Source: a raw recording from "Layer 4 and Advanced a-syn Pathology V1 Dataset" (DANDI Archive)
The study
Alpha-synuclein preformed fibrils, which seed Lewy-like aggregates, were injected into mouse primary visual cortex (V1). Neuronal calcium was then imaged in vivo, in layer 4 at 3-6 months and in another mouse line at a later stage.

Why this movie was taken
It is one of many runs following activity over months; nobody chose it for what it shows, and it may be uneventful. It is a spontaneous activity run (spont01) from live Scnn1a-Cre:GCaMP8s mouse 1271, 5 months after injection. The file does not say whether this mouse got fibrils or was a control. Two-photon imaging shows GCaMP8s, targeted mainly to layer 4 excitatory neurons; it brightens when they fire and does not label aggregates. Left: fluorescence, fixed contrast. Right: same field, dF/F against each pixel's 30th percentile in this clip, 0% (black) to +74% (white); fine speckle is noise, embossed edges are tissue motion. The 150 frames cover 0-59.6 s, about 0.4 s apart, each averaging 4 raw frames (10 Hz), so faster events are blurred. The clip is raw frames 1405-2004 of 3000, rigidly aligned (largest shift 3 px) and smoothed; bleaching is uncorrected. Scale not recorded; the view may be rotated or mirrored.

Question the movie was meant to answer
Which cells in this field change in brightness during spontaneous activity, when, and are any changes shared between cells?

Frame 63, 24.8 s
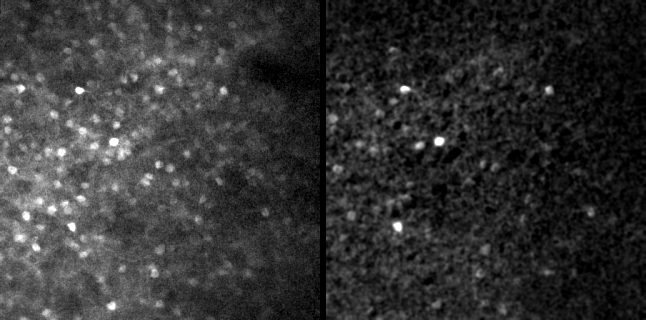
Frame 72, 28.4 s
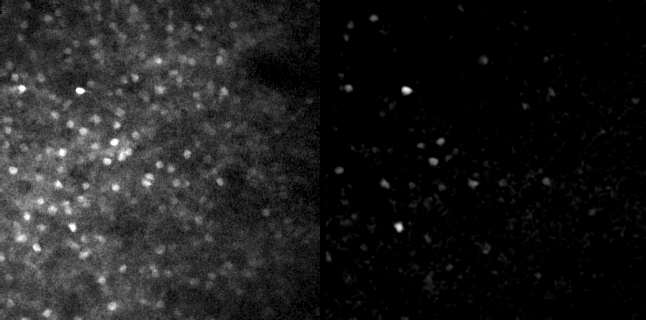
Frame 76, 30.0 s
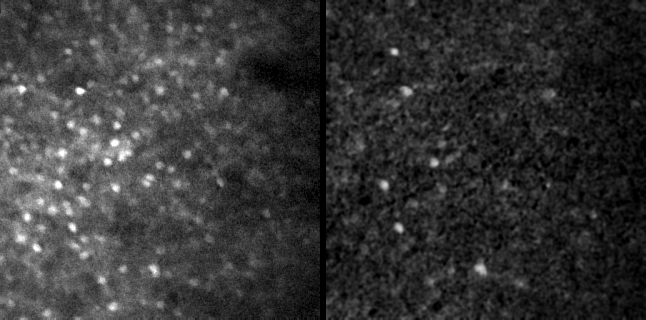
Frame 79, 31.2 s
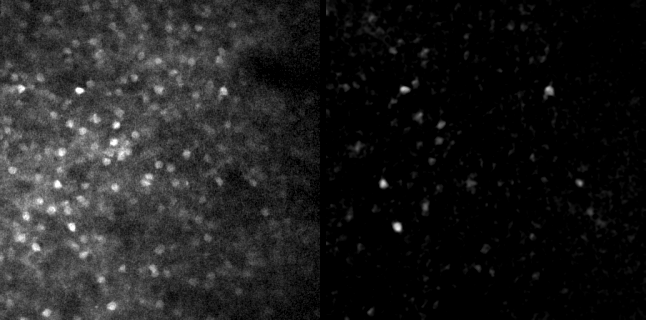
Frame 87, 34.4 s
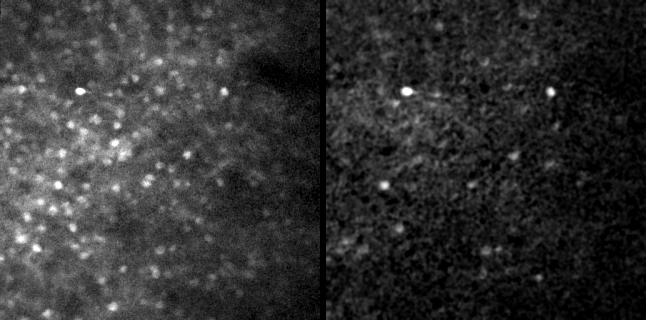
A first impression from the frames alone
One layer 4 neuron has seconds-long high-calcium episodes, after looking like a dark disk earlier in the clip. Frames: this soma is strong from about 24.8 to 37.2 s and again from 40.8 to 48.0 s, through several large swings of the haze, while most other cells burst for 1-3 s. At 5.6, 15.2 and 18.8 s the same soma is a distinct dark disk in dF/F while the haze around it is raised. Together these look like a switch between a low and a high state rather than a uniformly busy cell. Established: a single GCaMP8s transient decays within hundreds of milliseconds, so repeated spiking or altered calcium handling is needed. Caveat: a cell active for about a third of the clip raises its own 30th-percentile baseline, which helps make its quiet periods look dark. It is also among the brighter somata in raw fluorescence before it becomes active, so high indicator level or raised resting calcium should be considered. Treatment is unknown, so no link to alpha-synuclein can be made.

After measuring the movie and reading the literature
One visual-cortex neuron stays bright for 25 seconds
In this one-minute clip, one of 76 active cells in a mouse's visual cortex stayed bright for about 25 seconds while most brightened for only a few, but it rose and fell in graded steps rather than switching between two clear states, and a few cells in other recordings last as long.

Tests that came out against or could not be run come first. With the cell masked out, image similarity still correlates 0.37 with its trace, and removing focus-related terms cuts its longest run from 26.4 to 10.0 s at the 40% level, and from 16.8 to 7.6 s at 50%. That regression may also remove real activity. The full 10 Hz trace, spikes, behaviour and treatment are unavailable, so cause is untested.

What is seen: in this clip, 1 of 76 active cells is exceptionally persistent. It stays above 40% of its range for 26.4 s, and its longest run above half, 16.8 s, compares with a median of 4.4 s. Neuropil subtraction does not matter. The cell doubles between early and late periods while the median cell changes by 5% and its neighbours by -20% to +55%, so focus alone is unlikely to have produced the episode, although it may contribute.

The proposed switch is not supported. The cell starts fairly high, sinks, climbs, has a partial episode at 20-22 s, then the long one with three peaks. The pause at 37-41 s stays at least 76% above baseline. Mixtures do not single out two levels, with or without the 23 clipped frames, though that test is weak.

Processing shaped the impression. Clipping flattens the peaks; 0.4 s averaging hides separate transients; a one-minute excerpt makes a slow cell look like a state change; and the dark disk comes from the 30th-percentile baseline, 36% above this cell's 5th percentile. 5-6 of 118 ROIs pass the same test. None of these creates the raw twofold rise.

jGCaMP8s has a half-decay near 200 ms, so the cell fired repeatedly or cleared calcium slowly. Its steepest falls are slower than in 71 of 75 other cells, but 4 of 18 with similar signal-to-noise are slower still. Repeated firing is the better inference.

Other movies contain such cells: under a strict filter, 2 of 76, 2 of 67 and 3 of 69 run at least 12 s, and one in each at least 16.8 s; the gratings run has 0 of 57. The target itself fails that filter on focus. One movie was discarded for motion. The cell could not be re-identified.

Slow firing over tens of seconds is known from mouse cortex in vitro (PMC5766587); the nearest fibril study reports raised transient frequency and amplitude, not this (PMC8643497). No source paper was found. This is probably the slow end of ordinary activity, unusual in its field but not in the dataset.

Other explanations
1. Slow calcium clearance or buffering by high indicator level. For: high resting fluorescence (9th of 98), slowish falls, no visible dark nucleus. Against: falls are within the range of cells of similar signal-to-noise; the flat centre is shared by other bright cells at this resolution. About 15%.
2. Bistable high/low state. For: long dwell, quick onset at frames 61-64. Against: graded changes; mixture BIC does not single out two levels (all frames 1797, 1786, 1775; 127 unclipped frames 1468, 1468, 1455 for 1, 2, 3 components). Samples are autocorrelated, so this test is weak. About 7%.
3. Focus or motion as the main cause. For: correlation 0.37 and the shortened run after regression; the regression may also remove real activity. Against: a twofold change in one cell with neighbours nearly stable. About 6%; a minor contribution is likelier.
4. Display clipping and baseline. Explains the dark disk and flat top, not the raw twofold rise.
5. Fibril effect: untestable, treatment unknown.
6. Off-target interneuron: not excluded, no marker.

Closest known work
PMC5766587 (passages opened): nearest for timescale. Firing in mouse somatosensory cortex in vitro fluctuates from milliseconds to tens of seconds. Same: slow spontaneous activity. Differs: slices, electrodes, network correlations rather than one cell's calcium.
PMC8643497 (passages opened): nearest for the model. Two-photon GCaMP6s imaging of awake mouse somatosensory cortex 9 months after striatal fibrils; transient frequency and amplitude raised. Differs: area, indicator, known treatment; no tens-of-seconds episodes in the passages read.
PMC10060165 (passages opened): jGCaMP8s half-decay about 200 ms in mouse brain, so 25 s is not one ordinary transient.
PMC9699699 (passages opened): occasional ultralong calcium signals in cultured neurons with prolonged GCaMP6m expression, possibly linked to cell death. Differs: culture, virus.
PMC11452489 (passages opened): plateau depolarisations of 1-2 s in culture, far shorter.
What is left as new: only this example, in a GCaMP8s layer 4 clip.

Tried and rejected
An unclipped flank-pixel trace was too weakly calibrated (r=0.43 with the core); I combined the two panels. Ranking on clipped values exaggerated the run to 30 s and was replaced. The half-decay measure gave up to 20 s here because the cell keeps firing. The first comparison of fall speeds ignored signal-to-noise; the matched one weakens the slow-clearance case. My earlier statement that focus was ruled out is withdrawn, and the unfiltered count of long cells in rec_16238901 (16) shrinks to 3 under the filter. Matching the cell across runs failed. The last search was refused.

